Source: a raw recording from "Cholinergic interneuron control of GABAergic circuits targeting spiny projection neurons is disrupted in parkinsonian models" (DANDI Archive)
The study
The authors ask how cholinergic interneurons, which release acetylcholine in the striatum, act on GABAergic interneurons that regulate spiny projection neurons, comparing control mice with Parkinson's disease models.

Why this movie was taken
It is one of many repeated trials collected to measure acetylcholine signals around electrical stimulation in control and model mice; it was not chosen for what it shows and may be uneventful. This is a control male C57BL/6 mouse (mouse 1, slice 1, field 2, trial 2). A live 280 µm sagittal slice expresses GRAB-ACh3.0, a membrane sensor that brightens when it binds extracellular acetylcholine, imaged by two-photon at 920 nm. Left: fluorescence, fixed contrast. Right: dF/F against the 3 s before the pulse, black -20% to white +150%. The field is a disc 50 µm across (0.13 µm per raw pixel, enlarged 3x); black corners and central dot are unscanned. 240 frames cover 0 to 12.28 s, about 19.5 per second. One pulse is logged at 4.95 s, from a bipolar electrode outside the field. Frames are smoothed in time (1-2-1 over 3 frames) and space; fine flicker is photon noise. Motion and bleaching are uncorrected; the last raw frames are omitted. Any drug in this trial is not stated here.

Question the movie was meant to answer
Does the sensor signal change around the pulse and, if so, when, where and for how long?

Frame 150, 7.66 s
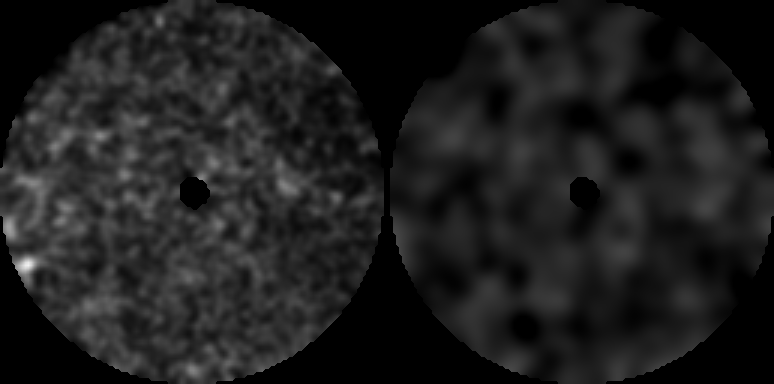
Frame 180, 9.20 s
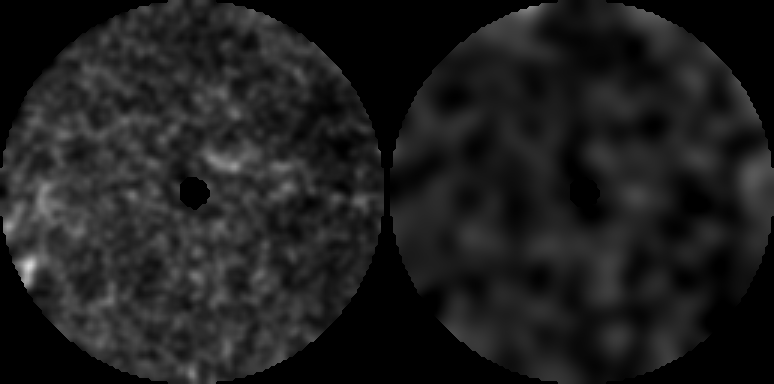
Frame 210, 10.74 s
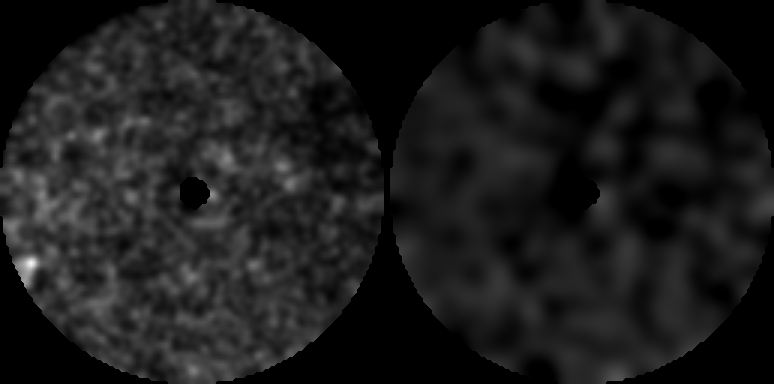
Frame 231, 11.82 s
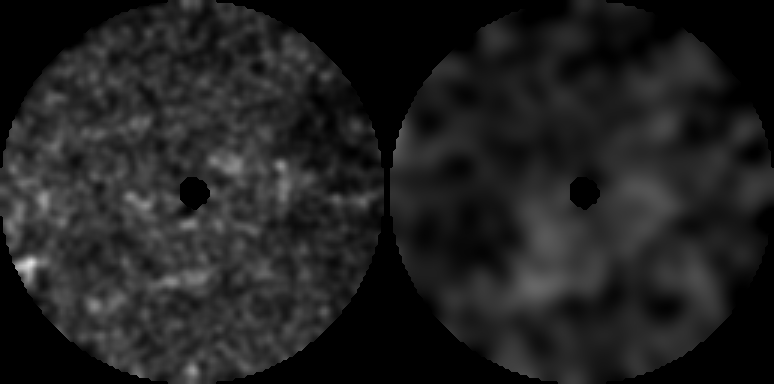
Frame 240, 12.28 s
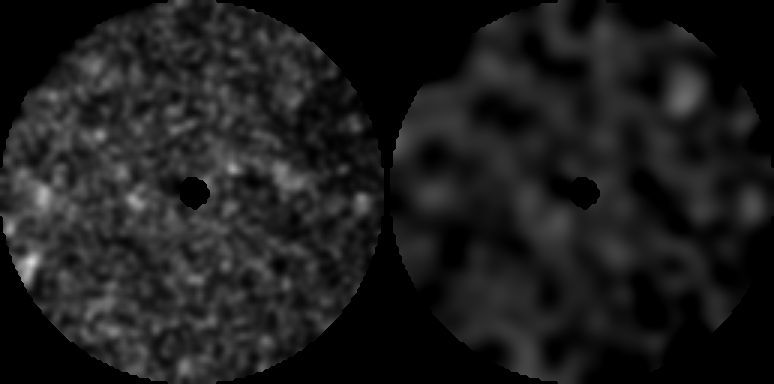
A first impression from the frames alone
Possible small spontaneous acetylcholine event 6.9 s after the pulse. Seen: GRAB-ACh3.0 joins into a broad rise of about 20-45% at 11.82 s. The central average gains about 15 points, roughly a seventh of the evoked response and about twice any other unstimulated central rise in this trial. It falls to about half within 100 ms, while the rim gains only 4-5 points. If scan order alone caused the centre bias, the rim should have caught up within two frames, as it did after the pulse; it did not. Known: cholinergic interneurons can fire spontaneously in slices, and one axon branches densely. Inference: one or a few cells released into part of the field. This is one event in one noisy trial.

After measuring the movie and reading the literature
Small unstimulated acetylcholine-sensor flash in a brain slice
Nearly seven seconds after the only logged electrical pulse, a patch of mouse striatum about 16 micrometres across briefly brightened by about a quarter and faded within about a quarter of a second, most simply explained as a small unprompted release of acetylcholine, but it was seen clearly only once, in one of six movies, and could not be tested with a drug.

What cannot be settled comes first: no blocker, mutant sensor, paired recording, raw frames or same-field repeat was available, so neither cause nor cell of origin was tested. The claim rests on 1 event in 1 of 6 movies.

Cholinergic interneurons fire on their own in slices (established knowledge), so an acetylcholine sensor might catch unstimulated release. The first reader saw a brief patchy rise 6.9 s after the only logged pulse, and it is in the pixels. The central average gains about 16 points, near a sixth or seventh of the evoked peak, while the rim gains 6-8. The patch is irregular, about 16 um in equivalent diameter; the upper-left quadrant barely changes at the same radius. It runs 3, 16, 29, 28, 19, 12, 8%, with decay near 0.16 s against 0.24 s for evoked release in those pixels.

Is it noise? In a broad search it supplies all 3 of 889 unstimulated frames above z 6, and 6 of 12 sectors rise together, against 4 in the next case. But single sectors are marginal (5.1 against 4.8 and -4.7), five sectors once fall together in this movie, and the strict held-out test gives only 1.4 sd.

Could processing have made it? The 1-2-1 averaging spreads a one-frame flash over three frames, but this lasts longer: 0 of 90 quiet times reach its later signal, with the caveat that the patch was chosen on the event. Spiral scanning can bias centre against rim but cannot spare one quadrant. The last 51 raw frames are omitted, so it ends 9 frames before the excerpt does and what followed is unknown. Lateral motion is too small; local axial movement remains possible.

Is it acetylcholine? Its fine pattern resembles the evoked response beyond resting brightness: inside the patch none of 131 null blocks matches it. That favours responsive sensor membranes over a gain change. Against tidy confinement, the match just exceeds null outside the patch too. One or a few spontaneously firing cells remains inference.

The weak candidate in the same slice fails this pattern test, leaving 0 of 5 repeats. The passages of the source paper that I read report only averaged evoked responses. PMC10611775 already shows acetylcholine release by one driven interneuron with this sensor, and spontaneous dopamine events. What remains is one probable example of an expected phenomenon, worth counting across the dataset's unstimulated stretches.

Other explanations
1. Chance plus search over places and times, about 12%: single-sector and held-out tests leave room; broad search and pattern test argue against.
2. Axial focus or tissue movement, about 6%: lateral motion is too small; a local axial movement is not excluded.
3. Laser or detector gain or stray light, about 2%: cannot spare one quadrant at the same radius, and gain would follow resting brightness, which it does not.
4. Late response to the pulse, about 3%: signal had been at baseline for seconds and no clear counterpart in the other three long movies.
5. Sensor or autofluorescence change without acetylcholine, about 2%: needs a mutant sensor.

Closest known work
Nearest: PMC10611775 (opened passages). Same: striatal slices, two-photon, GRAB-ACh3.0; driving one cholinergic interneuron reliably released acetylcholine (Supp. Fig. 2b, not viewed); spontaneous local dopamine release events occurred (spontaneous plus evoked about one per minute). Differs: its spontaneous events were dopamine and its acetylcholine was driven. Left as new: one unstimulated, patchy acetylcholine-sensor event of about 16 um.
PMC8878708 (opened): review and model of short-range, short-lived acetylcholine; no such event.
PMC12711930 (opened): heterogeneous acetylcholine transients in behaving mice, about 50-um tiles, iAChSnFR.
PMC13449880 (opened): GRAB-ACh3.0 in striatal slices; evoked signals only in the passages read.
Ten searches; absence from them is not proof of absence.

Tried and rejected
Rejected: saturation, lateral shift, scan-order ring, one-raw-frame flash (with ROI-selection caveat). My earlier wording that several sectors rise together only here was wrong: 4 of 12 rise at f152 of 792, and 5 of 12 fall at f69 of this movie. Not counted as events: the whole-field 4-5% step at f85-91 before the pulse, although its blocks f88-89 rank next in the pattern test (r 0.108, 0.104); the flickering upper-right spot, which peaks at 80% in this period but reaches 59% when quiet; the inner-quadrant rise at f32, pattern r 0.044.

